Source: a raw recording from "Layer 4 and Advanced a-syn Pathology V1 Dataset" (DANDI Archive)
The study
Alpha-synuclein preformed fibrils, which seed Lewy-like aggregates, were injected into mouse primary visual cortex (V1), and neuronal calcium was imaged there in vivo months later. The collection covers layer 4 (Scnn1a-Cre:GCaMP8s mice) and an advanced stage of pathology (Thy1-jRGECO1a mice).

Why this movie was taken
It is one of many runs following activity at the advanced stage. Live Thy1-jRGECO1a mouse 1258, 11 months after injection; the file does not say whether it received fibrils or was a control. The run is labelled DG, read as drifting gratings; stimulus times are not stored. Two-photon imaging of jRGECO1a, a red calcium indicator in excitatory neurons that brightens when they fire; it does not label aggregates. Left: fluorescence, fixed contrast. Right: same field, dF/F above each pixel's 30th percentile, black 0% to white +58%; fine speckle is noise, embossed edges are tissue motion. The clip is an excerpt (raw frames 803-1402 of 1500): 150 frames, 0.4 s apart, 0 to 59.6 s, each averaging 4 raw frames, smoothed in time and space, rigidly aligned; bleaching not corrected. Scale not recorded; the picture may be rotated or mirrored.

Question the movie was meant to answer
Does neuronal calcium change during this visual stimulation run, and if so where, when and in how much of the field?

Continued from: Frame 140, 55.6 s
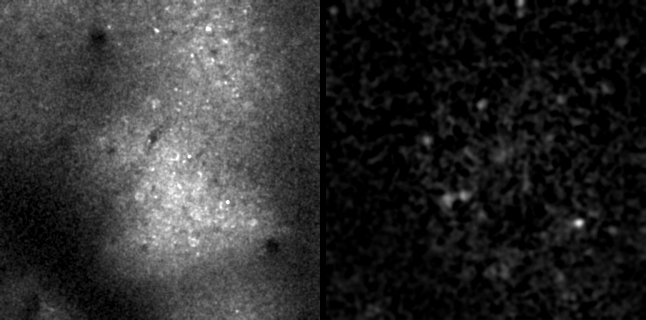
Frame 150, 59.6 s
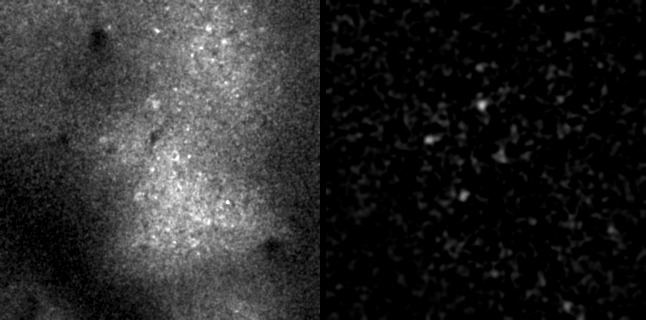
Firing hands over between sites once more, and the clip ends with weak activity at a few of them. The source near the round dark vessel fades by 56.4 s. A diffuse lift of about 3% crests at 56.4–56.8 s, again four seconds after the last, and two upper-tissue elements fire with it: the one that has joined each lift since 44.4 s, and the flank element seen at 16 and 21 s. The flank element outlasts both its partner and the lift before clearing by 58.4 s. Beside the round vessel, the earlier site brightens again with an adjacent spot, peaks at 58.8 s and is gone by 59.6 s. A repeat burst is likely, although the row of spots there could be motion duplicating one structure.

At 59.6 s a spot above the slit-shaped vessel, another nearby and a flank profile brighten. The first lies beside the soma that fired at 32.4 and 39.6 s, whose own signal stays near baseline, so it is probably a neighbouring cell or process. The last frame is also grainier, so its sharper outlines are not good evidence of returning focus.

Overall, calcium activity is sparse, brief and scattered at the level of single sites, on top of a diffuse signal that lifts every four seconds. That regularity suggests a response to repeated stimulation; tuning and an alpha-synuclein effect cannot be established from this clip.

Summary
Excitatory neurons in this mouse V1 still produce local calcium signals at 11 months, on top of a diffuse signal, probably neuropil, that rises and falls about every 4 s. Firing and synaptic input admit calcium, jRGECO1a brightens, and clearance dims it again. Ordinary diffuse lifts reach about 3–7% dF/F, cresting near 4.8, 8.8, 13, 16.8, 20.8, 24.8 and 28.4 s, and from 36.4 s onward every four seconds to 56.8 s. Two episodes are larger: the first two seconds, about 11% at the start, and the wave at 32.0–33.6 s, about 20%, which takes in almost the whole field, begins when the next lift was due and is largely over by 34.8 s. Scattered elements, some of them ringed probable somata, rise and fall within about one to three seconds, longer than the indicator's own decay, so firing is probably sustained. A cluster element is active near 5 s, an upper-tissue flank element at 13.6, 16 and 21 s. Two adjacent probable somata above the slit-shaped vessel outlast the wave and decline through 34.8 s. Two somata fire together at 39.6 s, and strong cluster bursts follow at 44.8, 46.4, 49.2 and 53.2 s. Small slow depth changes are likely, since the vessel's profile varies and fine structures lose about a tenth of their contrast near 7 and 36 s, but the same cells and puncta stay in view throughout.

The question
Yes, calcium changes. Where and how much: compact events more than 20% above their surroundings cover 0.8% of the field at most and about 0.1% on average, whereas the diffuse lifts spread over most of it. When: about every 4 s, in phase through 14 cycles with a mean amplitude near 3%. Compact events favour the same period, more loosely, tending to peak about a second after the diffuse crest. The best single-cell evidence is cells whose rings stay visible as dF/F falls: above the vessel at 32.8–34.8 s, and two somata at 39.6–40.4 s. The rhythm probably reflects repeated stimulation: three other grating-labelled 11-month runs, one in this mouse, crest within about 0.4 s of the same point in a 4 s cycle counted from the start of recording. The lifts grow with local fluorescence, so uniform screen light cannot explain them all, and in-plane motion is negligible. Two cautions remain: this mouse's 12-month run does not share that phase, and a spontaneous run in another mouse keeps a faint 0.4% component, ten times weaker than that mouse's grating run. The high start is not bleaching, as the lowest level comes at 7 s. Without stimulus times or treatment identity, tuning and an alpha-synuclein effect cannot be judged.

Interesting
1. Some sites are active repeatedly: the upper-tissue flank at 0.0, 13.6, 16, 21 and 57 s, a ringed cell below the vessel in the first two seconds and at 49.2 and 53.2 s, and an upper-tissue element with each lift from 44.4 to 56.4 s. A few excitable or similarly tuned neurons could dominate. Confidence is high for recurrence of the sites, low for tuning: the source above the vessel at 59.6 s is offset from the soma of 32–40 s and is probably a neighbour. Test with volumetric imaging and stimulus timestamps.

2. The diffuse signal follows the four-second cycle more reliably than single cells do. In other mice, V1 neuropil responds to moving gratings more reliably than nearby somata (PMC5519560). Here somata outlast the 32 s wave and the burst at 46.4 s falls between lifts, while the 32 s wave is too large for the cycle alone and may add arousal. Confidence is moderate. Test with stimulus times, motion-corrected soma and neuropil traces, pupil and running records, and controls.

3. Many bright puncta persist with little dF/F. They may be lysosomal indicator, known in these mice (PMC6181368), or lipofuscin, perhaps increased by age or pathology. Confidence is moderate that they are not firing, low on identity. Test with spectral imaging, LAMP1 and phospho-synuclein staining, and age-matched controls.

